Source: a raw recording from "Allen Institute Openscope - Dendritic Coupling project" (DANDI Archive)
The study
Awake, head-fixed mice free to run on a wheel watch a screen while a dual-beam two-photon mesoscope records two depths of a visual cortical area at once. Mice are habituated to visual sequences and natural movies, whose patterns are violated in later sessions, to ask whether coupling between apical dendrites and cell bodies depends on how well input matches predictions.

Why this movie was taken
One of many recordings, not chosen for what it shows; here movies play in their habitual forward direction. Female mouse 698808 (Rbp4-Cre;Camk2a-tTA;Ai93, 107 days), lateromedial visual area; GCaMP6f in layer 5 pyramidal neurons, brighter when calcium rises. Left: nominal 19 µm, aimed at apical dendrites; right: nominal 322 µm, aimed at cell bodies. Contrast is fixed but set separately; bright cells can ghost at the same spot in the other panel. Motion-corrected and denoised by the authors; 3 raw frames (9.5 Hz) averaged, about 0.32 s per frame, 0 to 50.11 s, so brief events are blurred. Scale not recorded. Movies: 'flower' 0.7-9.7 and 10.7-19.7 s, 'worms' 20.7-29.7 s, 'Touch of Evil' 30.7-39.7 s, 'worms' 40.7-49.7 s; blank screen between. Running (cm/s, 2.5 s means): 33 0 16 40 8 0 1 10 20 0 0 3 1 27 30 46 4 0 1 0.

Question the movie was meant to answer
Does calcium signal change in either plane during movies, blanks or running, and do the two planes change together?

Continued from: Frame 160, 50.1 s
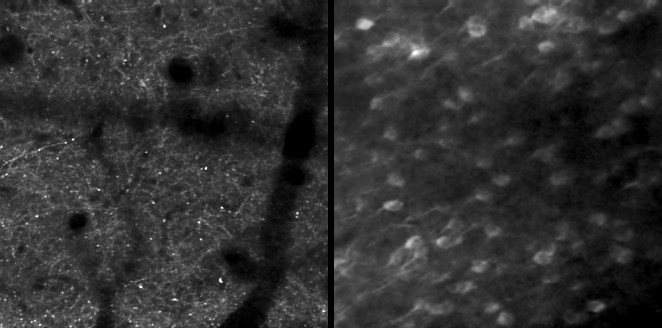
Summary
Layer 5 pyramidal neurons receive inputs near the soma and in a superficial apical tuft; back-propagating and dendritic spikes can link the two. GCaMP6f shows sparse activity throughout: individual somata flare, usually for a second or two, while most hold baseline. Firing passes between cells during movies, in blanks (10.1, 20.2 and 40.3 s) and while the mouse is nearly still (12.5–17.5 s).

The superficial plane is more episodic. Sets of branches flash at 4.7–6.0 s, at 14.8–15.1 s, three in turn at 24.0–25.5 s, and with a long process at 28.4 s, probably tufts invaded by back-propagating spikes or firing dendritic spikes. One branch set fires with the same thick deep process at 5.0, 15.1 and 24.9 s. Deep activity is densest at 36.6–38.1 s, during 'Touch of Evil' and fast running, with a forked superficial neurite active at 38.1 s. An exceptionally strong somatic burst follows at 40.7 s. In the final blank, a beaded superficial process stays raised.

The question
The movie answers this partly. Calcium changes in both planes during movies and at rest, and somata also fire in blanks. No movie onset or running bout recruits the whole population, but some cells follow the film. One soma fires at the opening of both 'flower' showings (1.3 and 11.0 s), a small soma fires 8.8 s into both, and another fires about 6.6 s into both 'worms' showings. Deep activity is more alike between two showings of one movie (similarity 0.24 and 0.30) than after shifting them in time (at most 0.16), which different movies do not match. With two showings each, this is suggestive. The number of active deep sites rises with running (rank correlation 0.46), but mostly because of 35–40 s; tuft activity shows no such trend.

The planes change together intermittently, more than chance shifts predict. The clearest case is the branch set that fires with one deep process on three occasions, two of them at rest. Two short segments also light with one edge soma at 5.7–6.0 and 45.7 s. Other somata surge without extended tuft flashes (7.6, 11.7 and 32.1 s), and tuft branches flash while somata fade at 28.4 s. In V1, tuft events are about 60% as frequent as somatic ones, and almost all also appear nearer the soma (PMC6974354); a somatic burst alone fits that, and a tuft event alone suggests a parent soma out of view. No branch is anatomically traced to its soma, so coupling strength stays unresolved.

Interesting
1. The same superficial branches and deep process light together at 5.0, 15.1 and 24.9 s, each about 4 s after a movie began, in 'flower' twice and then 'worms'. They may be one neuron's tuft and deeper dendrite, or separate cells with a shared input. I am fairly sure the pairing is real and moderately sure of one neuron; the stimulus link is weak, because later movies at that delay do not repeat it. Imaging the planes between, or sparse labelling, would trace it.

2. Somatic calcium outlasts dendritic calcium. After the bursts at 7.2, 40.7 and 45.1 s the process loses most of its signal while the soma keeps a quarter to a half. The somata at 40.7 and 45.1 s decay alike, to about a quarter in 0.6 s. Surface-to-volume ratio could explain the difference, or longer somatic firing. I am fairly sure of the difference, less of its cause, because display saturation hides peaks. Fast line scans with somatic recording would test it.

3. A long beaded superficial process is raised from about 43 s and strengthens from 47.3 to 50.1 s, much slower than the branch flashes. It may be a layer 5 axon with boutons, so some superficial signal may not be tuft calcium, or a tuft branch with repeated input. Confidence is low; beads alone do not separate the two. Sparse labelling with tracing, or a soma- and dendrite-targeted indicator, would test this.

